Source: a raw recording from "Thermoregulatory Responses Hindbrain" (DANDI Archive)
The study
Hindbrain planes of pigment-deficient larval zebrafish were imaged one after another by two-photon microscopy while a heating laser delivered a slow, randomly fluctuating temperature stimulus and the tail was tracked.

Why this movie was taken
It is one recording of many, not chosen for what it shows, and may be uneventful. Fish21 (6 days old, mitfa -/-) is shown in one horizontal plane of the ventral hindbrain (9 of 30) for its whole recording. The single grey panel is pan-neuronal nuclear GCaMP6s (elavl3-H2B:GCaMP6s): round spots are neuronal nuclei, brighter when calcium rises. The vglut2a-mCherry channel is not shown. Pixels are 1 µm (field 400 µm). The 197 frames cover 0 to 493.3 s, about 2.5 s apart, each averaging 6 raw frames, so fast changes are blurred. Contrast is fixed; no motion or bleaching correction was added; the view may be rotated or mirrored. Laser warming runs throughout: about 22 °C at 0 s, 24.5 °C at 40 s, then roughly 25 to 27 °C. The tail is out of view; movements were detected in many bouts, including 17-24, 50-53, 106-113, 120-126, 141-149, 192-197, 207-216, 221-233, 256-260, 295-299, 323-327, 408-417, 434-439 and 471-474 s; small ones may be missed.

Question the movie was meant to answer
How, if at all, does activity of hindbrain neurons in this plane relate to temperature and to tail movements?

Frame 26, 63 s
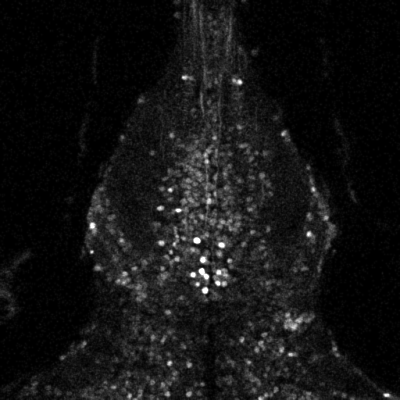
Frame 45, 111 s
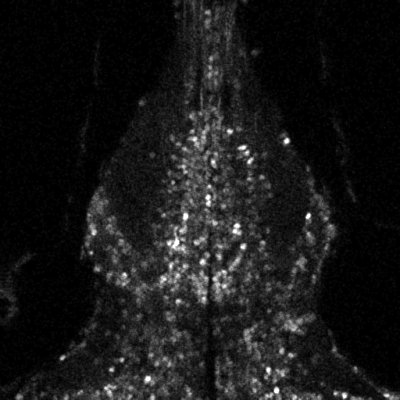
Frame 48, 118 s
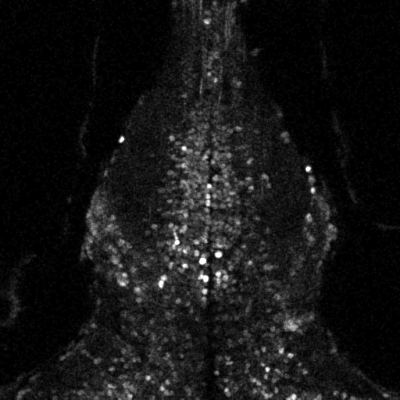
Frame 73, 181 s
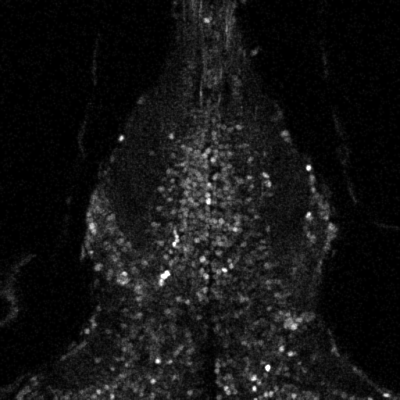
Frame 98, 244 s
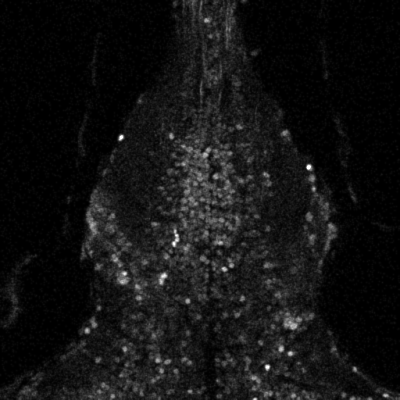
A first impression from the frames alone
Two hindbrain populations attach to different movements: a rostral midline cluster marks weak movements that the wide medial population ignores. The rostral cluster reaches about four times rest at 63, 118-126, 141 and 267 s while the wide population is quiet or fading. Strong bouts (23, 111, 327, 410 s) recruit the wide population, with the rostral group only as one part. The same nuclei return each time, so this looks like a fixed ensemble. The tail movements are known from the record. The rostral group's role (preparation, weak drive, arousal, or an untracked movement such as eye, jaw or gill) is inference; bursts at 171 and 456 s without tail movement leave room for untracked movement.

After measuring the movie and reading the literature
Seven midline hindbrain cells join gentle tail movements
In one larval zebrafish, seven nuclei astride the front hindbrain midline lit up as much around gentle tail movements as around violent ones, though not around every gentle one, while the wider movement population brightened mainly with violent ones.

Tests that cannot be run come first: tail amplitude and bout type, eye and jaw movement, and cell identity are not available, so cause and 'forward swim' are untested. Brain-image displacement stands in for vigour.

Seven nuclei straddling what looks like the rostral hindbrain midline in Fish21 brighten together (left-right r = 0.97). They reach four to six times rest at eight times between 62 and 271 s, while strong-bout cells are low. All seven do so again in late frames not used to select them.

The first reader's contrast survives only in part. On 20 held-out events, the peak response of the wide population, chosen by position, follows displacement (rho = 0.87); that of the seven does not clearly (0.31, p = 0.19). Their median response to gentle and strong movements is equal (3.0 and 2.9), and all seven have their best event among gentle ones. Measured as a rise from baseline, however, the groups do not differ. Fifteen midline nuclei taken by position alone do not differ per cell from the wide population (p = 0.37), and 28 of 75 wide cells also peak at a gentle movement. A broader 13-nucleus cluster correlates 0.71 with the wide population. So it is a subset within the midline cluster, not the whole cluster, that stands apart; three neighbours prefer strong bouts.

It does not mark gentle movements as a class: 11 of 17 give a local rise of at least 1, and 5 of 17 less than 0.5. Of 23 peaks, 18 lie within 2.5 s of a detected movement, more than in shifted data, and 3 lie far from any. Activity is high after 4 of 8 strong bouts and concentrated in 50-300 s.

Raw-data handling: averaging six frames into 2.5 s, with slow nuclear calcium signals, blurs order and lets close events overlap, so the early rises at 63 and 141 s and some event counts could come from it. Clipping hides peak heights. The excerpt is the whole recording. None of these would produce selected nuclei rising severalfold in a stable image.

One of five other movies (Fish39) has a movement-locked midline group, with a non-significant lean to gentle movements (p = 0.08) and no firing away from movement. None of five shows the bursts.

The nearest paper I opened, PMC10545542, describes medial forward-swim neurons distinct from struggle neurons; the source paper, PMC10310322, reports segregated swim-start and vigour coding. What remains new is a mixed local arrangement and an episode of bursts in one fish: a new case of a known kind.

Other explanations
(1) State or arousal signal (for example raphe) after some strong bouts, raising the chance of gentle movements: about 22%. For: activity high for tens of seconds after 4 of 8 strong bouts. Against: low after 4 of 8, discrete bursts, no sustained phase in Fish39. Test needed: serotonergic or noradrenergic label; cannot be run here.
(2) Untracked movement (eyes, jaw, gill, fins): about 18%. For: 3 of 23 peaks far from tail movements, covarying lateral-edge and caudal cells. Against: 18 of 23 coincide with tail movement. Test needed: eye and jaw video; cannot be run.
(3) One movement drive with one gain and threshold, a saturating response included: about 7%. For: equal medians for gentle and strong movements fit a low-threshold saturating cell. Against: silent at several gentle movements, and all seven have their best held-out event among gentle ones.
(4) Focus or z shift: about 2%; it may lower strong-bout values, but cannot raise these nuclei severalfold in a stable image.
(5) Temperature: about 1%.

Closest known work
Nearest: PMC10545542 (opened): medial V2a reticulospinal neurons from r2 to r8 except r6 are recruited for the forward component of swims; in the medulla a medial forward cluster is recruited more in forward swims than in escape or struggle, and escape/struggle cells are lateral. Same: medial cells active in gentle swims, other cells in violent ones. Differs: V2a only, struggle comparison medullary, bout types from kinematics. Left as new: only the local mixing of seven such nuclei with strong-bout cells and the episodic bursts, in one fish.
PMC10310322 (opened): source paper; swim-start and vigour coding segregate.
PMC4841782 (opened): r2-3 turning clusters, left-right antiphasic; this group is bilateral (r = 0.97).
PMC6134141 (opened): medial glycinergic stripe locked to swimming; no weak/strong split in the passages read.
PMC12151342 (opened): same research line; nothing on this ensemble in the passages read.
PMC3752323, PMC4751628, PMC13384494: not opened, search abstracts only; ventromedial spinal projection neurons, dorsal raphe.

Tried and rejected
Lagged and thresholded model of the strong-bout population: cross-validated R2 = 0.25 for a 20-nucleus version of the group. Rhythmicity: none clear. Temperature: none. Neighbourhood glow: an annulus correlates 0.72 but peaks at 0.67 dF/F. With a broader 13-nucleus cluster, its correlation with the spatial wide population is 0.71, so the dissociation appears only after selecting seven. Position-only midline mean does scale with displacement, held-out rho 0.56, p = 0.01. Rise-based comparison: no difference. Cross-fish residual screen: invalid in Fish39, since its first component was not movement. My first version called the 187-189 and 251 s bursts movement-free and said early rises were frequent; both are narrowed here.

